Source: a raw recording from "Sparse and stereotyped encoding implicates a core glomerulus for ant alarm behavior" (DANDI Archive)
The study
The authors use two-photon calcium imaging in living clonal raider ants (Ooceraea biroi) to ask how alarm pheromones are represented across the glomeruli of the antennal lobe, the brain's first smell centre, and how alike this is between individuals.

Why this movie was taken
It is one of many recordings in which one ant receives an alarm pheromone, a general odorant or paraffin oil (control); it was not chosen for what it shows. Here a worker, 97-104 days into adulthood, gets 48% 4-methyl-3-hexanol, an alarm pheromone, from 2.3 to 7.3 s. Olfactory sensory neurons express GCaMP6s (ObirOrco-QF2, 15xQUAS-GCaMP6s), brighter when calcium rises; the signal comes from their axons in the right antennal lobe. Up is lateral, right is anterior, though the picture may be rotated or mirrored. Left: fluorescence. Right: largest dF/F among planes against the first two volumes, black (0% or less) to white (+360%); falls are not shown. Both are projections of 8 planes, 35-140 µm deep, 15 µm apart, so depth is lost. 40 volumes, about 1.2 s apart, 0 to 47.18 s; 0.385 µm per pixel. Sideways movement was corrected, but not depth drift or bleaching; movement or drift can cause speckle, patches or bright edges at right.

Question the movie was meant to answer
Does fluorescence in the antennal lobe change around the odour period, and if so where, when and for how long?

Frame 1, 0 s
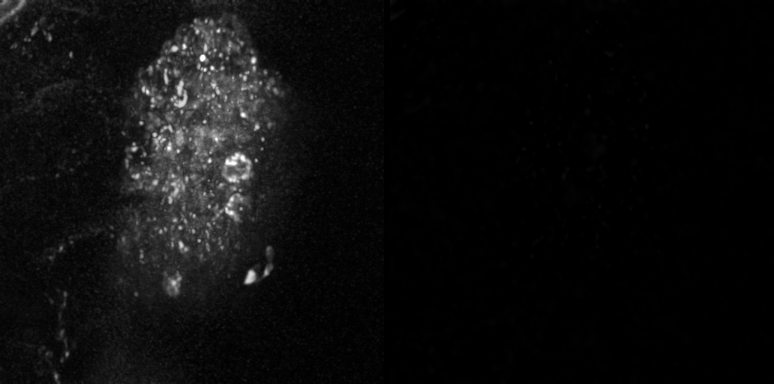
The axon terminals of olfactory sensory neurons in this worker's right antennal lobe are at rest, before any alarm pheromone arrives. In ants generally, each neuron sits in the antenna, where an odorant receptor paired with the co-receptor Orco forms an odour-gated cation channel. Odour binding drives spikes along the antennal nerve, and calcium enters the terminals and triggers transmitter release onto projection neurons and local interneurons. Axons sharing a receptor converge on one glomerulus, so an odour's identity becomes a spatial pattern among roughly 500 glomeruli in this species. GCaMP6s, carried only by the sensory neurons, reports that input rather than the output of the lobe.

The resting indicator outlines the lobe as a dense, speckled mass of terminals. A ring of bright terminals near its anterior side probably marks the rim of one glomerulus, though most glomeruli overlap in the projection. Brightness here reflects indicator amount as well as calcium, so bright spots need not be active axons. The near-black dF/F map fits a quiet lobe but proves little, because this volume is part of its own baseline.

From 2.3 s, 4-methyl-3-hexanol will test whether the alarm signal recruits a few glomeruli or many, and how long their calcium stays raised.

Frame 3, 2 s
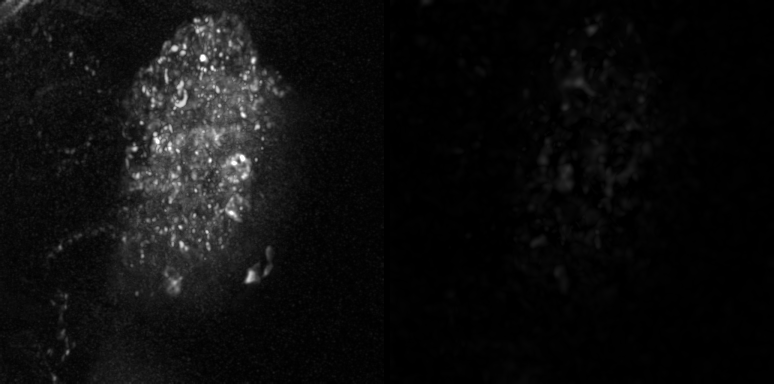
The sensory terminals show no clear odour response yet. The alarm pheromone's valve opened only about a tenth of a second before this volume began, and vapour still has to reach the antenna, open receptor-Orco channels and drive enough spikes to load the terminals with calcium.

The faint, patchy dF/F rise is scattered across the whole lobe, with slightly stronger patches in its lateral part and toward its posterior side. Several resting structures changed form at the same moment: the presumed glomerular rim looks less complete, tissue at the far lateral-posterior corner dimmed, and fine fibres posterior to the lobe became clearer. The brain therefore probably shifted slightly in depth, perhaps as the ant moved, bringing different terminals into each plane. This is also the first volume outside the baseline, so such shifts now show.

A few patches could be the first calcium entry, but only if they strengthen and hold their glomerular shape during the odour.

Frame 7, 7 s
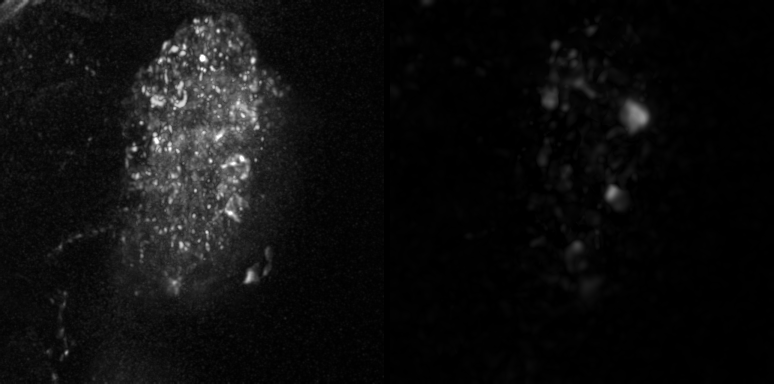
The alarm pheromone has now recruited a small, selective set of sensory axons, whose terminals are filling with calcium as the odour valve closes. At 6 s, faint rises appear at the lobe's anterior edge, just medial to the presumed glomerular rim, and in its lateral-posterior part. By 7 s the first two are strong and compact and the third is clearer, while weaker rises emerge toward the medial end. Their rounded, glomerulus-like shapes, growing in place while the lobe's outline holds still, fit convergent axons firing together better than tissue movement.

Most of the lobe stays near baseline, so this is sparse input rather than general excitation. The nearly 4 s lag after the valve opened is probably mostly delivery, since receptor gating and GCaMP6s are faster; in a later study by this group, the switch to the odour vial came 3 s after the trigger (PMC11265976). The unequal rises may reflect different receptor affinities.

A pair of central patches, clearest at 2-4 s, weakened by 5-6 s while the odour sites began to rise, so it was probably not odour-driven.

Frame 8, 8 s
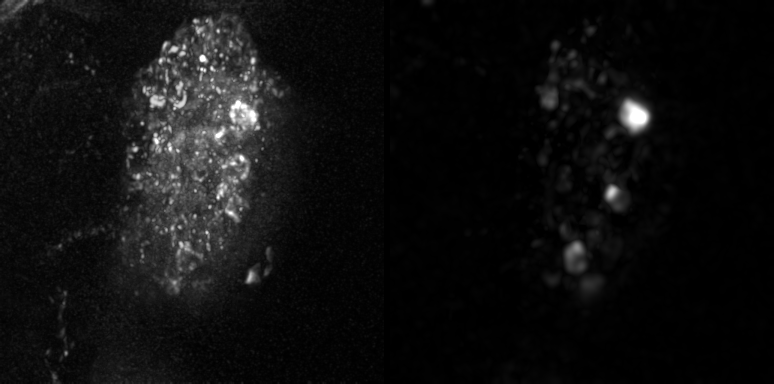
The recruited sensory axons keep loading calcium even though the alarm pheromone's valve closed about a second earlier. Odour is probably still reaching the antenna and driving spikes, either as lingering vapour or because delivery trails the recorded valve times; a rig described by this group had a 3 s switching delay (PMC11265976). GCaMP6s also accumulates and releases calcium slowly, so the signal can outlast the firing.

The rises are unequal. The lateral of the two strong anterior glomeruli now reaches the map's ceiling (+360% or more), so its true peak is hidden; its terminals also stand out in the raw fluorescence as a bright, speckled ball that was only starting to show at 7 s. The site near the presumed glomerular rim brightens mainly in one half, suggesting two neighbouring glomeruli with different input. Toward the medial end, a faint patch has become a distinct rounded glomerulus with weaker neighbours beginning to rise around it, while the lateral-posterior site has changed little.

The lobe's outline is steady and most of it remains near baseline, so the input grows mainly at the sites already active, with only weak additions beside the medial glomerulus.

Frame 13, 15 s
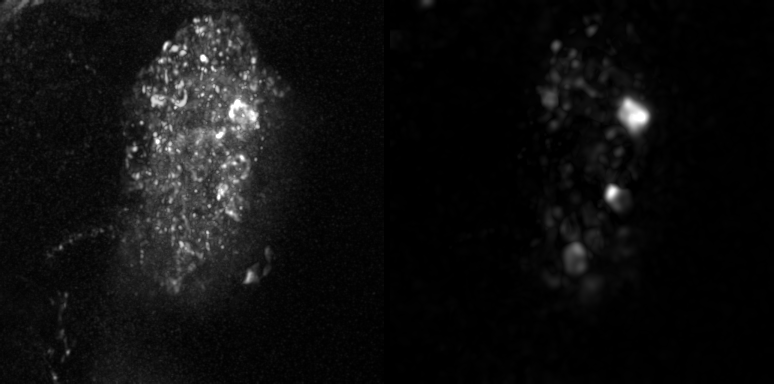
The recruited sensory axons pass their peak and begin a slow, uneven recovery, still well above baseline about 7 s after the alarm pheromone's valve closed. In the lateral anterior glomerulus, the area at the map's ceiling is largest around 10-11 s and then shrinks, though the core is still saturated at 15 s. The medial glomerulus peaks earlier, at about 10 s.

Near the presumed rim, one half reaches the ceiling at 11 s and its core stays there, averaging highest at about 12 s. Its partner peaks near a third of that level and dims by 15 s, which fits two neighbouring glomeruli with separate inputs. Beside the medial glomerulus, weak rounded rises strengthen to a maximum at 10-11 s. Their drop at 12 s may be partly focal, because the central pair of patches vanishes at 12-13 s too, as the lobe's texture moves back toward its starting appearance.

Indicator decay alone, typically a second or two for GCaMP6s, probably cannot sustain the strongest sites. Late or lingering odour, slow odour release from receptors or continued firing could, and the strongest-responding axons would fall below threshold last. Local inhibition onto terminals may also contribute, but it is not visible here.

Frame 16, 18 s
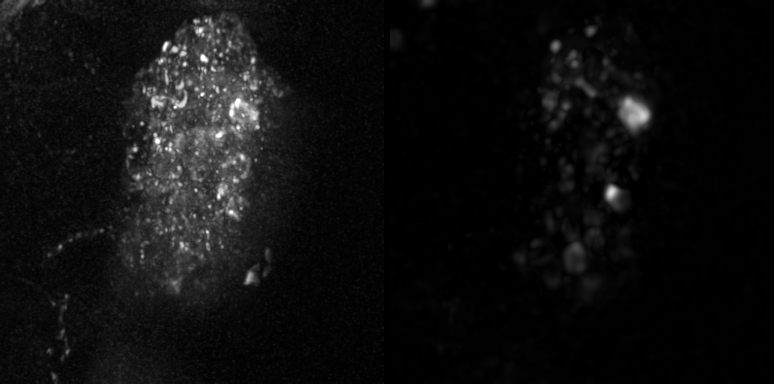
The recruited sensory axons keep clearing calcium, slowly and without any convincing change in which glomeruli are active, about 11 s after the alarm pheromone's valve closed. In the lateral anterior glomerulus, the saturated core shrinks at 16 s and falls below the map's ceiling by 17-18 s, so its decline can now be followed directly. Its anterior tip and lateral edge stay brighter than the middle, which could mean uneven terminal density or two glomeruli overlapping in depth.

Both halves of the site near the presumed rim lose about a fifth of their signal over this interval, and the medial glomerulus falls faster, by more than a third. Several sites falling together, with the lobe's outline steady, fits waning odour drive better than drift. The decline is still slower than GCaMP6s alone would usually allow, so the axons are probably still firing at a falling rate.

A small patch in the lateral part moves the other way, having climbed since about 4 s to near +165%. It ignores the odour's time course, so it is more likely displaced tissue than new recruitment. A faint patch posterior to the medial glomerulus at 18 s is too slight to judge.

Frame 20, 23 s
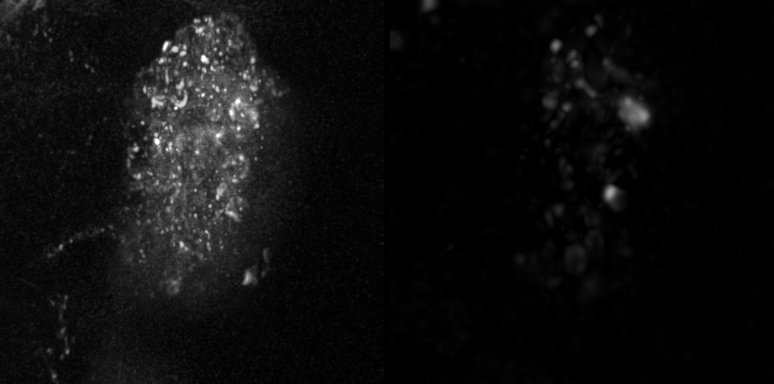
The recruited sensory axons go on losing calcium at different rates, about 16 s after the alarm pheromone's valve closed. The lateral anterior glomerulus falls steadily, and its terminals stand out less in the raw fluorescence. The brighter half of the site near the presumed rim falls less: the two peaks were about equal at 17-19 s, and by 23 s the near-rim one is slightly higher. Its dimmer half has dropped to about a quarter of its own maximum, against about a half for the brighter one, which strengthens the case for two inputs. The medial glomerulus is now only a faint disc.

The near-rim axons reached their peak later and now decline more slowly, which weakens the earlier idea that response strength alone sets which axons stay active longest. Receptor affinity, odour unbinding or adaptation probably differ between the sites.

The presumed rim itself has lost more than a third of its raw fluorescence since the start, a loss that began before the odour response and that dF/F cannot show. Gradual loss of focus, with some bleaching, explains it better than suppressed firing. The small lateral patches, including an elongated one, barely fade while the glomeruli dim, which also fits a depth shift better than odour-driven input.

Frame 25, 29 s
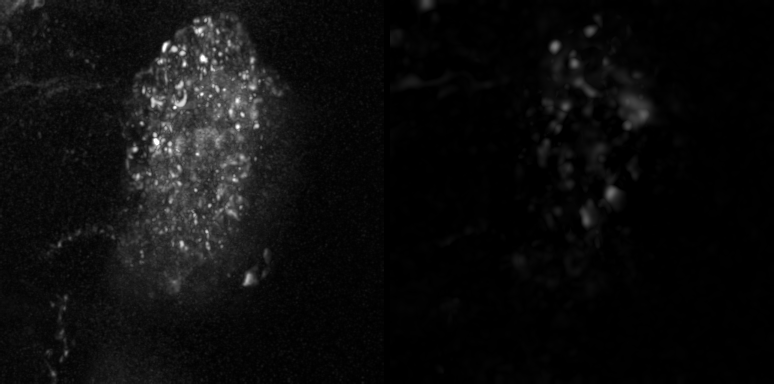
The original responders keep losing calcium about 22 s after the alarm pheromone's valve closed, while a likely depth shift adds other signals around them. The lateral anterior glomerulus fades to a dim, uneven patch, and its terminals no longer stand out in the raw fluorescence. The near-rim axons dim more slowly and keep the higher peak, which supports different recovery rates at the two sites. The medial disc is almost gone.

A patch just posterior and medial to the near-rim site strengthens at 24 s and persists unevenly, while the paired central patches brighten at 24-27 s and fade by 29 s. The pair has the same form and place as the patches seen at 2-4 s, before any odour response, so it is not newly recruited. Spontaneous firing could explain it. However, a branching fibre posterior to the lateral lobe comes into view at 28-29 s in both the raw image and dF/F, as another posterior fibre blurs and the central texture changes. Tissue moving through the planes is therefore probably more likely, and it could also exaggerate part of the original sites' decline.

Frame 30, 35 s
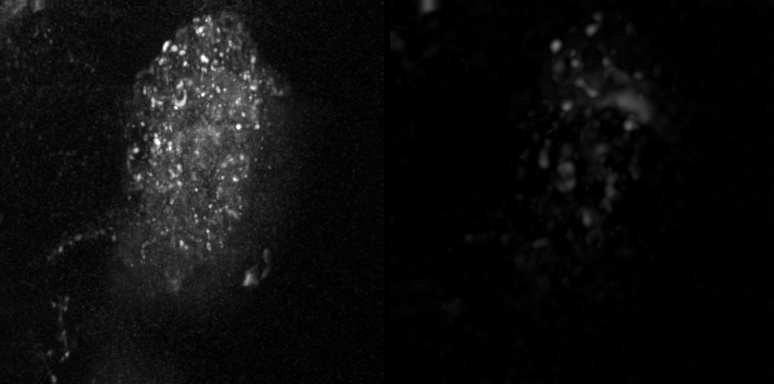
The original odour input is now nearly spent, about 28 s after the alarm pheromone's valve closed, and tissue position probably shapes much of what remains. The near-rim axons, which had held out longest, dim to a thin, broken remnant by 35 s, and the patch just posterior and medial to them fades alongside. This fits their last firing ending, although the rim's terminals also look less distinct in the raw fluorescence, so part of the loss may be focal.

At the lateral anterior glomerulus, the uneven patch gives way to a smooth, dim crescent reaching farther posteriorly. That is a change of shape more than a simple decay, so residual calcium there is hard to separate from shifted tissue.

The paired central patches return at 30 s, weaken at 31 s and then persist from 33 s, while the posterior fibre drops out of view. Spontaneous firing remains possible, but these exchanges strengthen the case for movement through depth over late recruitment.

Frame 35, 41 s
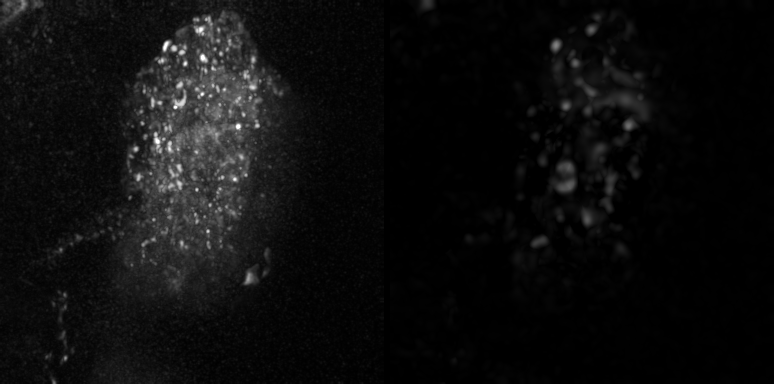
The sensory input evoked by the alarm pheromone does not return. About 34 s after the valve closed, the lateral anterior glomerulus has dimmed further, its smooth crescent fading unevenly to a faint band. Residual calcium clearing from these terminals could explain this, but so could a small change in focus. The near-rim remnant stays weak and broken, with no net loss, so it may now owe more to displaced terminals than to continued firing.

The central pair brightens at 36 s, weakens slightly around 39-40 s and is strongest at 41 s, while the patch posterior and medial to the near-rim site varies roughly in step. A small medial-posterior patch also strengthens at 36 s and persists. By 41 s the fibre posterior to the lobe has changed from a short curve to a longer, more diffuse strand reaching toward the lobe. Loosely matched changes in separate structures point to continuing movement through depth, possibly from the ant itself. Spontaneous activity cannot be excluded, but these late patches are poor evidence for a second odour response.

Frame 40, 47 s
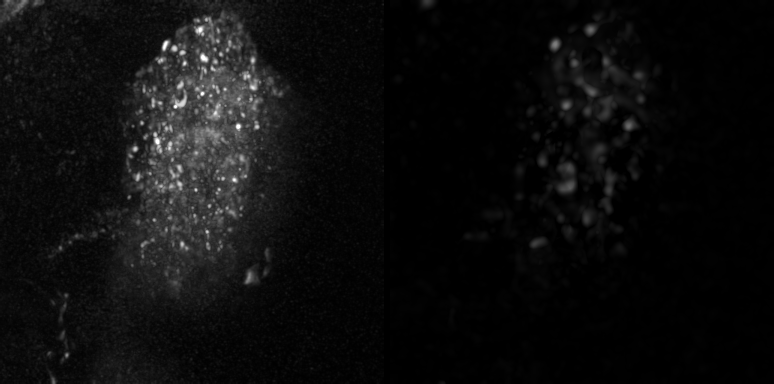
The alarm pheromone's input is over: the sensory axons show no clear odour-driven calcium as the recording ends, about 40 s after the valve closed. At the lateral anterior glomerulus, most of the remaining crescent vanishes within one volume, between 41 and 42 s, after many seconds of slow fading. In that same volume the presumed glomerular rim becomes easier to see again and the lobe's texture moves back toward its starting appearance. Calcium clearing should be more gradual and would not restore the rim, so the tissue probably slipped partly back in depth, and the late crescent was probably largely displaced tissue; this weakens the earlier residual-calcium reading.

The central pair dims with it, then partly recovers, dips again at 45 s and rises by 47 s. The near-rim remnant and several small spots vary roughly in step, which fits small depth movements better than independent firing, though spontaneous activity remains possible. A faint patch near the former crescent appears only in the last volume, too late to interpret.

Overall, a sparse set of glomeruli responded from about 6 s, peaked around 10-12 s and faded at different rates. Drift makes their exact return to baseline uncertain after about 28 s.

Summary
In ants, olfactory sensory neurons detect odour in the antenna and send axons to the antennal lobe, where axons sharing a receptor meet in one glomerulus. GCaMP6s here reports calcium in those terminals, so the movie shows input to the lobe, not its output. The terminals were quiet at 0 s; patches at 2-4 s were probably a depth shift. Faint rises at 6 s became clear by 7 s, as the valve closed. A lateral anterior glomerulus, a site near the presumed rim and a medial glomerulus responded most, with weaker sites around them, while most of the lobe stayed near baseline. Calcium kept rising after the valve closed at 7.3 s and peaked around 10-12 s. The medial glomerulus was nearly gone by 29 s, the lateral anterior one was dim by then, and the near-rim axons lasted to about 35 s. Delayed or lingering vapour and continued firing probably prolonged the response. Tissue movement through depth was present from about 2 s and increasingly mixed with the fading signal after about 24 s.

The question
Yes, fluorescence rises around the odour period, in a sparse set of glomeruli. The movie answers where and when it starts clearly, but how long it lasts only partly. Compact, rounded rises begin at 6-7 s and are unmistakable at 8 s, at two anterior sites and one medial site, with weaker lateral-posterior and medial ones. The strongest site saturates the map from 8 s until about 16 s, hiding its true peak. At 18 s both anterior sites remain well raised. By 35 s little odour-driven signal is left, and the patches at 47 s lie mostly elsewhere, probably from drift. A second trial of the same odour in this ant (rec_16001109) raises the same main sites with similar timing. A trial with 4-methyl-3-heptanol (rec_16000845) strongly raises the near-rim site but hardly the medial one, nor the lateral anterior one during the odour response. Airflow alone is therefore an unlikely cause, though a paraffin oil trial was not seen. Sparse alarm pheromone responses among about 500 glomeruli are also reported in other ants of this species (PMC11265976).

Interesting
1. Glomeruli recover at different rates: the near-rim axons peak later and outlast both the lateral anterior site and the medial one. The second trial repeats this order. Receptors may differ in affinity, odour unbinding or adaptation. Fairly sure of the order, less of the late decay, since drift affects it. Repeated trials at several concentrations, with antennal recordings and measured vapour, would test this.

2. The near-rim site brightens mainly in one half, and the halves recover differently: by 23 s the brighter half keeps about half of its peak, the dimmer about a quarter. It may be two neighbouring glomeruli with different receptors, or one with uneven innervation. Fairly sure of the divergence, unsure of the boundary. Viewing single planes, then staining glomerular borders in the same brain, would decide.

3. A pair of central patches shows at 2-4 s, before any odour response, vanishes at 12-13 s at the height of the response, and is strongest at 36-41 s. Spontaneous firing is possible, but tissue movement is more likely because the lobe's texture moves back toward its starting appearance when the pair vanishes, and fibres outside the lobe change too. Low confidence in a neural origin. Paraffin oil trials with a calcium-insensitive second fluorophore in the same axons would separate activity from movement.

